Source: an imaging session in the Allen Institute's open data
# The neuron that was paid for ordinary activity: motor cortex around a one-second drink

For 22 minutes, one neuron in a mouse's motor cortex controlled a water spout. The brighter the neuron's calcium signal, the faster the spout approached, and the mouse was rewarded on 106 of 116 trials. That looks like mastery. Yet the rule was so lenient that the neuron's resting activity would have done about as well. Its burst rate was three times as high just after the drink, when it could earn nothing, as during the trials, a gap that opened mainly late in the session. On the one trial when a large burst brought the spout in within a second, the mouse did not lick in time.

Activity in this patch of cortex was organised around the drink. Nearly every cell brightened as the first lick approached. About half then fell back while the water was being taken, and rose again as licking drew to an end. The cells that rose most toward the lick were largely those that had surged together at rest, before the day's first trial.

## The circuit and the task

Layer 2/3 of motor cortex combines input from sensory cortex, frontal cortex and thalamus, and excites the deeper neurons that project to the brainstem and spinal cord. Other work has shown that animals can learn to drive single motor cortical neurons for reward (Fetz, 1969; Prsa and colleagues, 2017). Such experiments ask how a brain finds, among all its active cells, the one that earned the reward.

Here, 25 hand-picked cells were imaged 58 times a second, 150 µm deep in the primary motor cortex of a three-month-old, water-restricted male mouse. That depth corresponds to upper layer 2/3. The mouse's genotype marks no cell class, so the cell types are unknown, as is its earlier training. About 100 seconds of rest preceded the task.

Each trial began with a tone. The signal of one cell, the conditioned neuron, then had 10 seconds to move the spout 7 mm. A lick within two seconds of arrival released water. After a pause of at least three seconds, and once the neuron was briefly quiet, the spout withdrew. The mouse typically reached the still-moving spout 0.5 s before the water came, licked about seven times a second, and stopped 0.8 s after the water.

Activity is given as percent fluorescence above each cell's low baseline, and differences as percentage points. Quiet periods read about 9%. Each signal also includes light from neuropil, the mesh of axons and dendrites around the cell.

## The conditioned neuron succeeded without improving

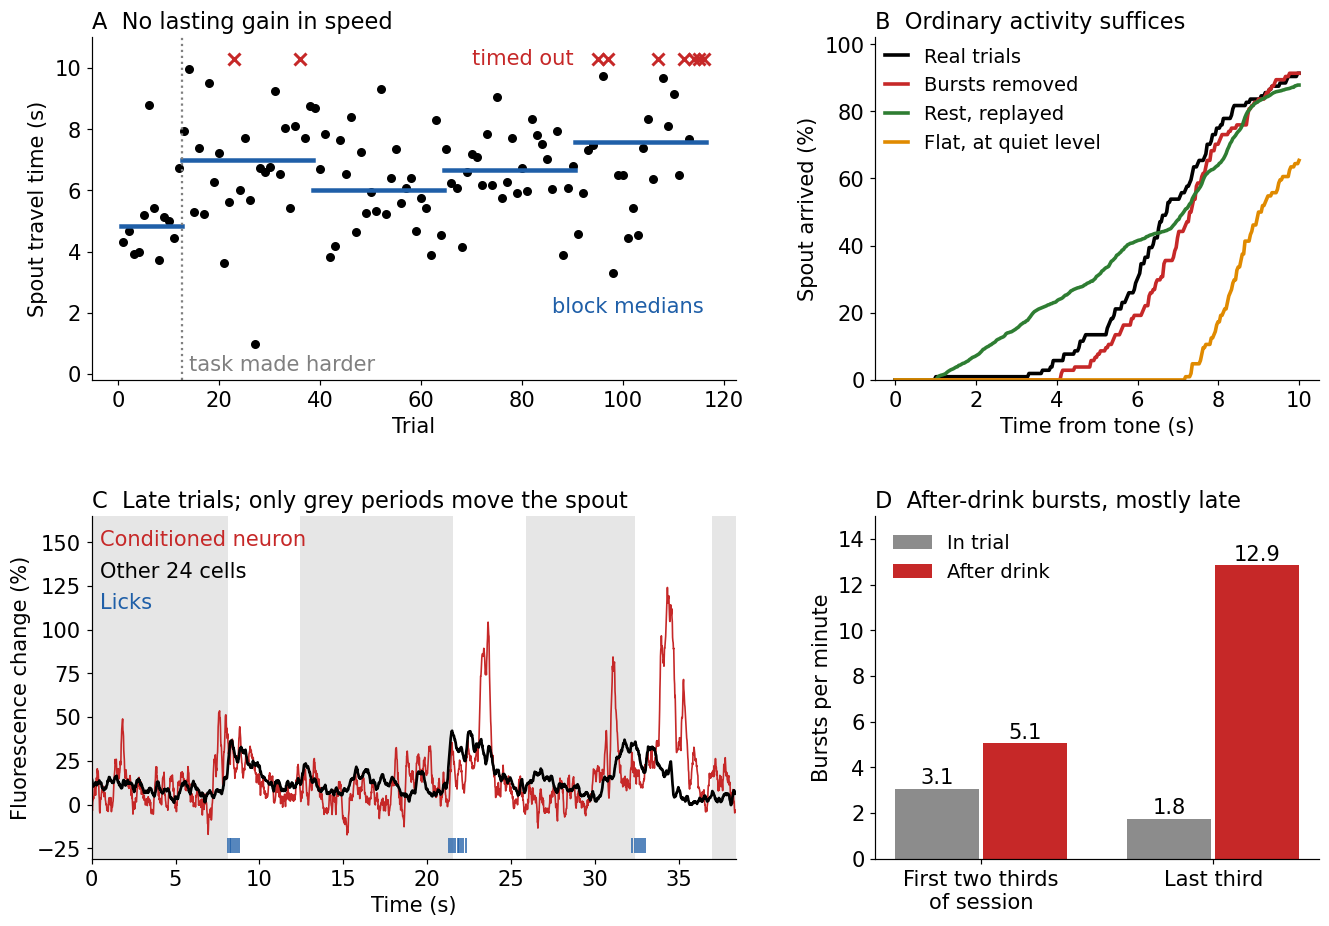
The spout arrived in a median of 4.8 s over the first 12 trials. The task was then made harder by cutting the spout's response to the neuron by 18%. Over the next four blocks of 26 trials, median travel times were 7.0, 6.0, 6.7 and 7.6 s, with no reliable trend (panel A). Seven of the nine time-outs came in the last 22 trials. On the final three the mouse never touched the spout, perhaps because it was sated.

The neuron had little need to change. Its signal exceeded the level that moves the spout about three quarters of the time. Its resting activity, replayed through the harder rule, would have delivered the spout on 89% of attempts, against 91% in the real trials (panel B). Nor did it concentrate its activity in the trials. With start times shifted at random, the same signal would have been faster, at 5.9 s against 6.7 s. The rule that the neuron be quiet before a trial contributes to that gap.

The spout began to move at about 1%, well below the neuron's quiet level. A flat signal held at that quiet 9%, with only frame-to-frame noise added, supplied about 70% of the real drive and succeeded on 65% of trials. Held at 12%, just under the neuron's average during trials, it succeeded on 95%. Most of the journey thus needed only a steady glow, which could be resting calcium, low-rate firing or neuropil light.

A plausible explanation for the lack of improvement is that reward had almost nothing to select. When ordinary activity nearly always succeeds, doing more saves only a few seconds. This session therefore says little about whether the cell could have been trained under a stricter rule.

## Its bursts were rarely needed, and most frequent after the drink

The conditioned neuron produced 68 clear bursts during the task, meaning transients at least 50 points above what the other cells' activity predicted. They came at 2.4 per minute during trials and 1.3 per minute during drinking. In the two seconds after the last lick, the rate was 7.6 per minute (examples in panel C). That window held 27 bursts where chance predicts 11 (p < 0.001). Still, only about a quarter of drinks were followed by a burst, and the much longer trials held about 30 in all. The resting rate was 6.4 per minute, from only 11 bursts, so the cell may be held back during trials more than it is excited afterwards.

Most of the excess came late (panel D). Over the first two thirds of the session, the neuron burst 5.1 times per minute after drinks and 3.1 during trials, a gap that could be chance. In the last third the rates were 12.9 and 1.8. The counts are small, and a tiring or sated mouse could explain the change as readily as learning.

Of the 106 rewarded trials, 78 contained no clear burst before the spout arrived. Even with smaller transients included, bursts supplied only 12% of the drive to the spout. Removing them in a replay lowered success from 94% to 92% and added 0.6 s to the journey.

If synapses strengthen when a cell fires strongly shortly before reward, this neuron was badly placed, since most rewards came with no burst before them. That is a guess about why it did not improve.

## The surrounding cells rose with the coming lick

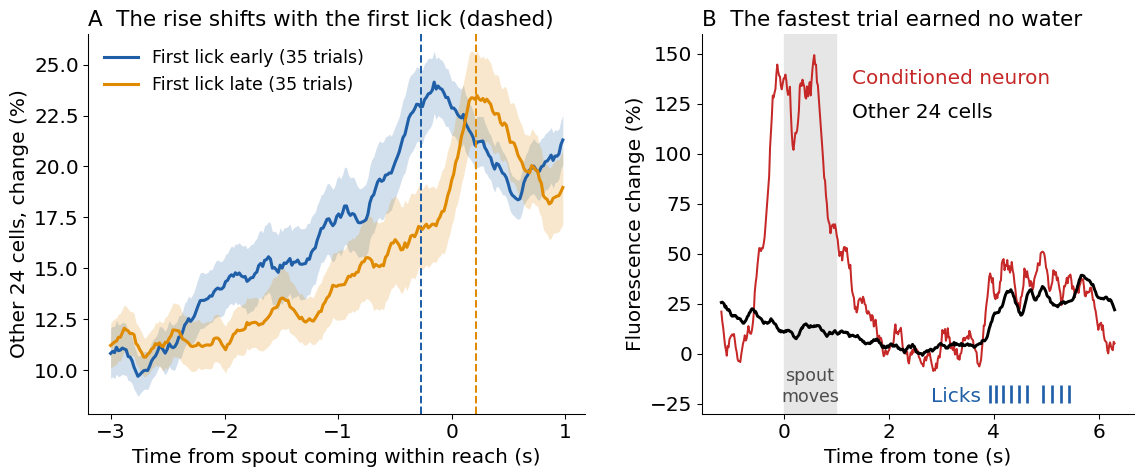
Between the quiet early part of a trial and the first lick, 24 of the 25 cells brightened significantly, by about 14 points. The conditioned neuron ranked only seventh in the size of this rise, and the other cells' activity accounted for about a quarter of its fluctuation within trials. As the cells brightened, the commanded speed of the spout grew from 0.7 mm/s to 1.6 mm/s in the final second.

Some rise is guaranteed, because the spout tends to arrive when activity happens to be high. In the replay of rest, this alone produced a 4-point rise in the other cells before arrival. The real rise, measured the same way, was 12 points.

The rise also followed the tongue somewhat better than the spout. Measured from the moment the spout came within typical reach, early and late first licks were 0.48 s apart, and the corresponding peaks of activity were 0.38 s apart (panel A). On held-out trials, lick time explained 20% of the variation in activity and the spout's approach 17%. In the four time-outs with licking, the other cells reached 18–24% around the deadline. In the five without a lick they stayed at 6–13%, though in only two of these had the spout come within typical reach.

One trial pulled neuron and neighbours apart (panel B). The conditioned neuron began a burst just before the tone, reached about 150%, and delivered the spout in 1.0 s. The other cells did not rise. The mouse licked 2.9 s after arrival, too late for water, and only then did they brighten. On this occasion, at least, the neuron's success seems to have caught the animal unprepared.

A possible mechanism is a loop through the apparatus. The approaching spout prompts the mouse to get ready, readiness raises local activity, and that activity brings the spout in faster. Movement-related activity is known to be widespread in the mouse brain (Wang and colleagues, 2025). Here, "getting ready" could include arousal, a shift of the paws, or licks that fell short of the spout.

## Half the cells dipped in the middle of the drink

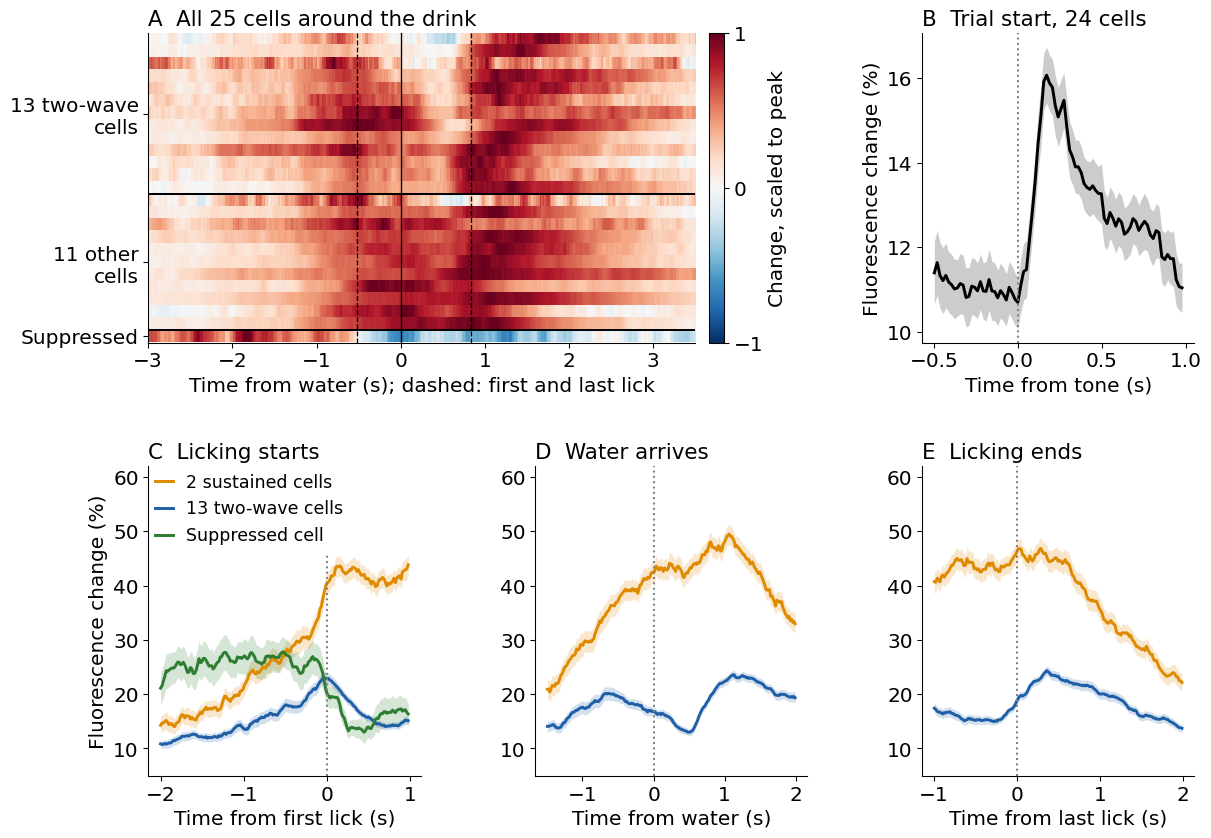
Thirteen of the 25 cells made two waves with a trough between them (panels A and C to E). They averaged 9% early in the trial and 21% at the first lick. They fell to 14% while the mouse drank, then rose to 23% after the last lick. The trough came 0.5 s after the water, with the tongue usually still working. Some cells fell all the way back to their quiet level. The pattern was repeatable: ten cells picked out on half the trials all showed both the fall and the recovery on the other half.

The first wave belonged to the start of licking. It peaked at tongue contact, and the time of that contact explained 15% of held-out variation, against 6% for the time of water.

The second wave is harder to assign. On average it was half grown at the last lick and peaked 0.3 s later, which looks like a stop signal. But it kept time with the water. Whether licking ended 0.6, 0.9 or 1.1 s after the water, the wave was half grown at about 0.8 s. In long drinks it therefore rose while the mouse was still licking, and was about half as large. Water was not required, however, since the same cells rose toward the end of eight of nine bouts of dry licking.

The trough gave similarly mixed evidence. In 28 bouts that began well ahead of the reward, the cells had dropped 5 points before any water arrived. Yet the nine wholly dry bouts showed no trough on average. Both settling into licking and receiving water may contribute.

One reading is that these cells are driven by changes of action, such as reaching for the spout and finishing the drop, and are less needed while brainstem circuits keep the licking rhythm going. In other work, cerebellar Purkinje cells ramp before both the start and the end of lick bouts (Gaffield and colleagues, 2022). The cerebellum reaches motor cortex through the thalamus, so it is a candidate source. A simpler possibility is that the mouse holds its body still for the half second it takes to collect the drop, and then moves again.

## Two cells stayed high, and one dropped out

The trough was not a dimming of the whole field. At the moment the two-wave cells were lowest, two others stood at 43%, having started the trial at 10%. They reached that level just after the first lick, held it through the bout and declined afterwards. Such cells could carry the continuing state of drinking, although slowly clearing calcium would also hide a brief dip.

One cell stood apart from all this. It was the only one without a significant rise toward the first lick, and it was uncorrelated with the average of the rest (−0.07 in the task, 0.00 at rest, against about 0.55 for a typical cell in the task). It was often active during the approach, then dropped at tongue contact, from 26% to 15% within about a third of a second (panel C). That took it below its early-trial level of about 20%, just as its neighbours were brightest.

Local inhibition recruited at the start of licking could produce this drop, as could the loss of an excitatory input. Calcium signals cannot distinguish the two. The cell does show that the shared signal did not dominate every part of the image.

## The tone recruited cells together, the drink in rough order

The start of a trial excited 18 of the 25 cells, the conditioned neuron among them, by about 5 points (panel B above). They reached half their peak at about 0.1 s, all within a tenth of a second of one another, too close for any order to be resolved. The response was as large late in the session as early. It was not tied to spout contact, which never came sooner than 2.7 s after the tone. The spout starts moving with the tone, so either could be the trigger, although its much faster withdrawal, seen against falling activity, excited no cell detectably.

Around the drink, cells were more spread out. They reached half their rise between 1.1 and 0.2 s before the first lick, with a median of 0.5 s. The conditioned neuron was among the earliest, as expected of the signal that brings the spout. The 19 cells that rose after drinking did so between 0.2 s before and 0.3 s after the last lick. Both orders repeated moderately from one half of the trials to the other (rank correlations of about 0.5).

This contrast suggests two kinds of drive. The tone probably arrives as a brief common input, which may be seen partly in the neuropil. In other work, a go tone reaches motor cortex through the midbrain and thalamus within tens of milliseconds (Inagaki and colleagues, 2022), although a small startle could also explain the response here. The slower sequences may reflect cells tied to successive parts of the action, or differences in how quickly their calcium builds up.

## The pattern was already there at rest

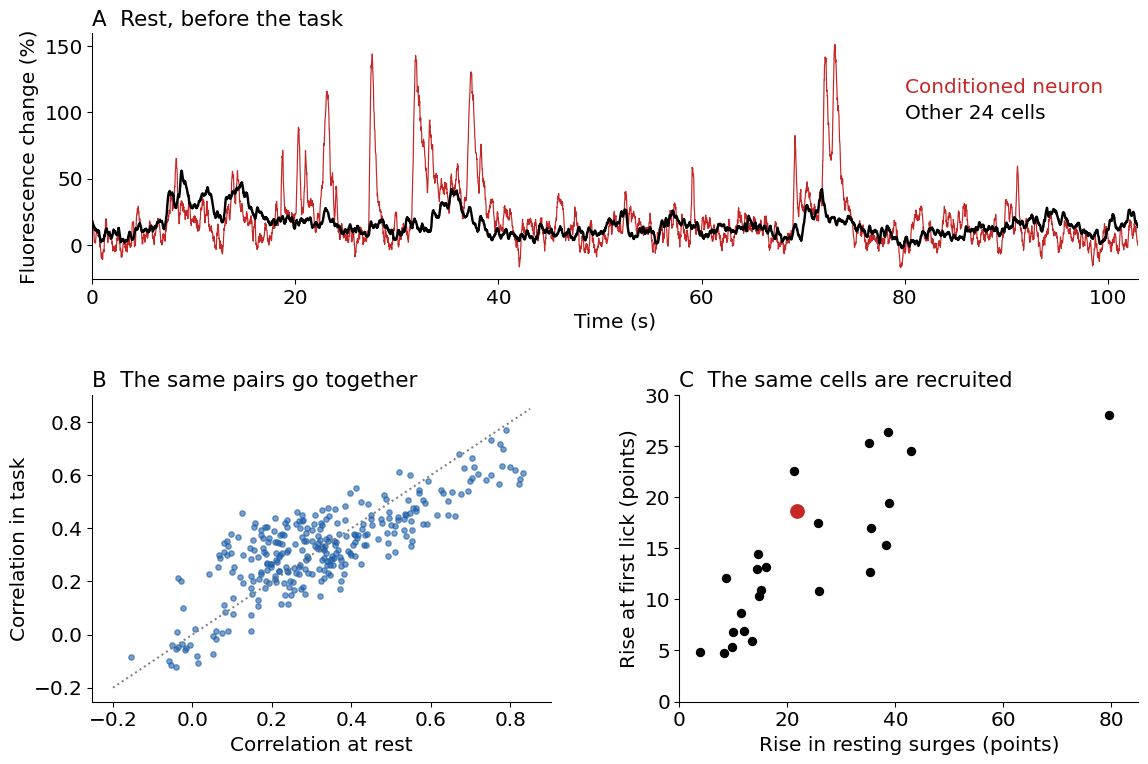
Before the day's first trial, the cells surged together in a few episodes that peaked at 37–51% (panel A). These were at least as large as the typical peak around a drink, 33%. The conditioned neuron already showed its two kinds of activity: a modest share in the common surges, and large bursts of its own.

One shared fluctuation accounted for 39% of the variance at rest and 38% in the task. The average correlation between two cells was 0.32 and 0.33. Pairs that went together at rest also did so in the task (similarity 0.81 across 300 pairs, panel B). With the shared fluctuation removed, the similarity was still 0.65, whereas shuffling cell identities never gave more than 0.27. A uniform background glow cannot account for that finer structure, though neuropil shared by close neighbours could contribute.

The cells most recruited by resting surges were also those most recruited at the first lick (correlation 0.80, panel C, or 0.56 after allowing for some cells having larger signals throughout). The match was weaker for the after-drink wave (0.60), for drinking itself (0.51) and for the tone (0.35). The task seems mainly to have set the timing of an existing pattern, probably laid down by shared inputs and local connections, and perhaps shaped by earlier training. The resting surges may well have been fidgets, since body movement was not measured.

Responses were not entirely fixed. A little past mid-session, one cell's response around the water fell from 29 to 6 points, though it still produced transients as large as before. Several others fell by half or more, and the average of all cells went from 14 to 10 points. A change of posture or thirst would explain this as readily as plasticity.

## How far this goes

These are 25 selected cells in one mouse on one day. Their frame-to-frame noise was independent, so none appears to be a duplicate. Brain motion is an unlikely source of the main pattern. Sideways shifts stayed within about 2 µm, though the image moved nearly 1 µm on average with each drink, and estimates of depth scattered by about 5 µm. Together these explained a median of 3% of a cell's variance. Both waves and the trough persisted after allowing for them, and in 25 trials with no detected sideways shift. Motion was sampled only once a second, however, so brief movements could have been missed.

Neuropil is the larger uncertainty. It probably inflates both the number of responsive cells and their correlations. Slow drift matters too: the other cells' baselines rose by a median of 16% while the conditioned neuron's stayed flat, so a slight loss of focus on that cell could have hidden a small gain.

Neither problem readily explains the timing of its large bursts. In this session, the neuron's ordinary brightness carried the spout most of the way, and a rise shared with its neighbours hurried the last stretch as the mouse prepared to drink. The activity most clearly its own was rarely needed and, late in the session, was most frequent once the water was gone.

